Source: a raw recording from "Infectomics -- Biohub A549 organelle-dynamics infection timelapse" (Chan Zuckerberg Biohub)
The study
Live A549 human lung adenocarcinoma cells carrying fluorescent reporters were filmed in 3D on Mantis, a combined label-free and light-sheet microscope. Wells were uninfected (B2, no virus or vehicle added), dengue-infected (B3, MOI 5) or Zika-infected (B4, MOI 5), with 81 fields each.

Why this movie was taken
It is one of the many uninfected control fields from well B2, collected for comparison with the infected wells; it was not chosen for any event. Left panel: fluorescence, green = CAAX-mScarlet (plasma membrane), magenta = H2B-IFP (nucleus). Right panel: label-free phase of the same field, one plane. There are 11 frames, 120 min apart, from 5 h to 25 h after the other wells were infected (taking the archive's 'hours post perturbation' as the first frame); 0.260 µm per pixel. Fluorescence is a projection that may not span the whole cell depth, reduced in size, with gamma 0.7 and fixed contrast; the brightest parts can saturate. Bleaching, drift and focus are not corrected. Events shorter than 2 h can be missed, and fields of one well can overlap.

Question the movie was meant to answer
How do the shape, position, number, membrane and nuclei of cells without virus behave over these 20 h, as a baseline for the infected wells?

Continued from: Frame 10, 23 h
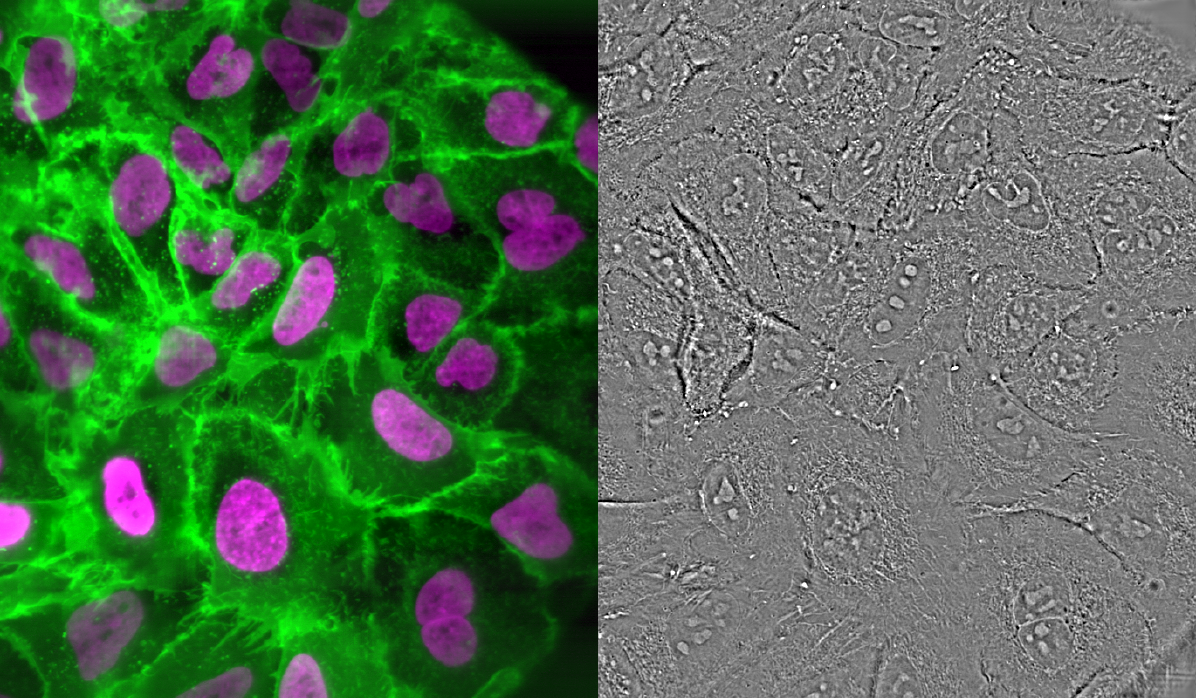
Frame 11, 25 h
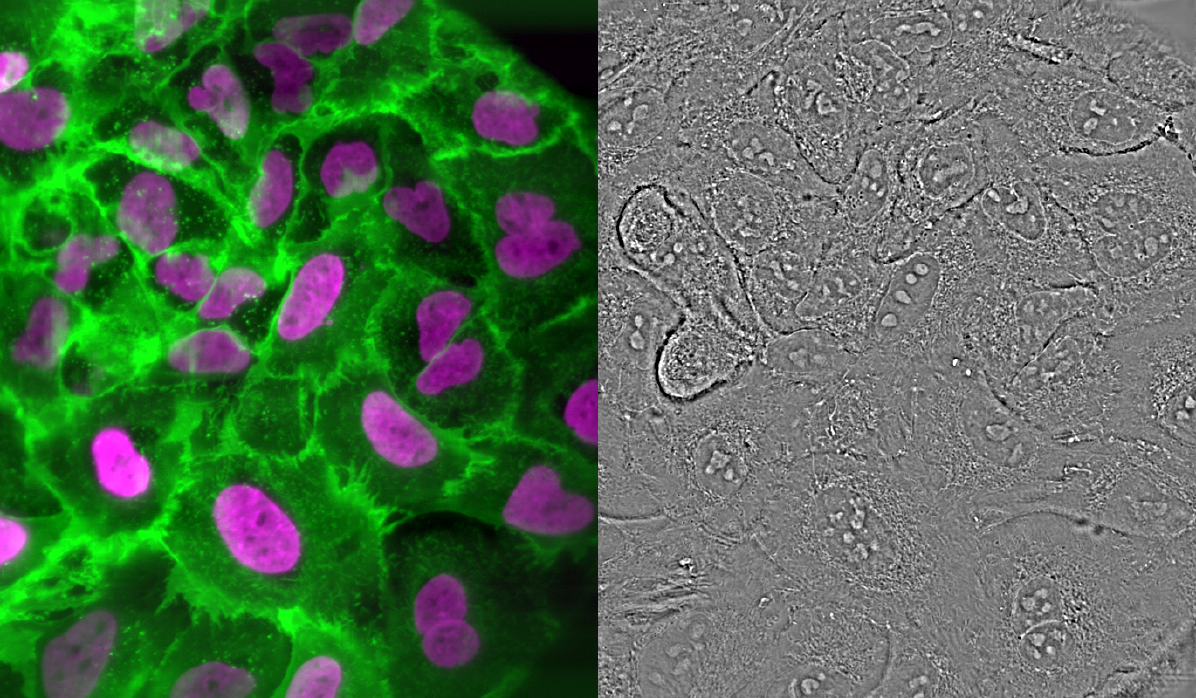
The main change is in the former three-armed cell. Its ridged body has become two rounded, refractile lobes some 20 µm across, each ringed by CAAX-mScarlet and joined by a narrower region where a flat neighbour's lobed nucleus also lies. Each lobe holds its own faint H2B, so these are probably two thick daughters, their chromatin largely missed by the projection as in earlier thick pairs. The body already had two lobes with a boundary between them at 19 h, and six hours is too short for a second cycle, so a division around 19 h followed by renewed contraction is the simplest reading. One tall cell with fragmented chromatin, contracting without division, remains possible.

The refractile knot between the upper-right pair persists, which fits a midbody awaiting abscission or its remnant. The large speckled nucleus has lengthened and become smoother with clear nucleoli, so late G2 is less likely. In the central daughter pair, one curled nucleus has filled out while its sister keeps puncta in a notch. Beside them, another nucleus has flattened along a membrane boundary, probably from neighbour pressure.

No death is evident. As a baseline, uninfected cells close gaps, round up, divide and show both transient and persistent nuclear irregularities.

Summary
A549 cells cover open substrate by combining adhesion, actomyosin contraction and protrusion with division. From 5 to 11 h they mainly crawled and spread. A three-armed cell pulled in its tail by 11 h, and a broadening neighbour nearly closed the central gap. By 15 h the three-armed cell had protruded again toward the side it had left.

Divisions became visible later. Condensed H2B marked mitosis at 13 h and 17 h, with daughters by 15 h and 19 h. Another pair of daughters was present at 17 h. At 19 h there was a refractile pair, respread by 21 h, and a probable pair at the left edge. At 21 h came a central pair, respread by 23 h, and a probable pair from a neighbour with a curled nucleus. Two more pairs appeared at 23 h, one at the upper right edge. That is about nine divisions, several inferred from new nuclear pairs alone. The three-armed cell had two lobes at 19 h and again at 25 h; it probably divided around 19 h, but this is unproven. Nuclei moved, indented and refilled throughout, and the field ended nearly confluent.

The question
The movie answers it partly. Uninfected cells migrate and reshape (5 to 15 h), and nuclei rise from about twenty to just over thirty by 25 h, through division plus probable movement across the field edges. CAAX-mScarlet marks ruffles, retraction fibres, puncta and increasingly continuous cell borders. Nuclei can be lobed, budded, waisted or paired without virus (5, 11 and 25 h). Cells can round up and turn refractile (19, 21 and 25 h), and one at the right edge did so around an interphase nucleus from 17 to 21 h, so neither feature alone indicates infection. I saw no clear death. One field, two-hour gaps and incomplete projection of tall cells prevent firm rates. H2B signal fell by at least 40% from 5 to 9 h and then nearly levelled off. Other fields, including a dengue-well field, also dimmed early, so this is probably imaging rather than biology. The movie cannot show how infected cells differ.

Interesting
1. The former three-armed cell stayed narrow and thick while neighbours flattened, and its arm lay across their territory (11 and 15 h). It may crawl over them, which could also explain its faint H2B. Low reporter expression is unlikely, because its nucleus was as bright as its dimmer neighbours' while flat at 5 h. Confidence is moderate. The full z-stacks would show its height, nuclei and any cleavage.

2. Two touching nuclei, apparently the same pair, stay together at the lower right with no clear CAAX line between them (7 to 25 h); phase already shows a crescent across the single lobed mass at 5 h. This could be a binucleate cell from failed cytokinesis, or one bilobed nucleus. Confidence is low to moderate. Lamin and DNA-content staining with 3D membrane imaging would separate these.

3. CAAX-mScarlet puncta repeatedly sit in nuclear notches (5, 9, 23 and 25 h). The Golgi or centrosome region may press into the nucleus, or membranes may simply fill existing hollows. The association is fairly clear but its cause is not. Live Golgi, centrosome and lamin markers, with microtubule disruption, would test whether the notches refill.

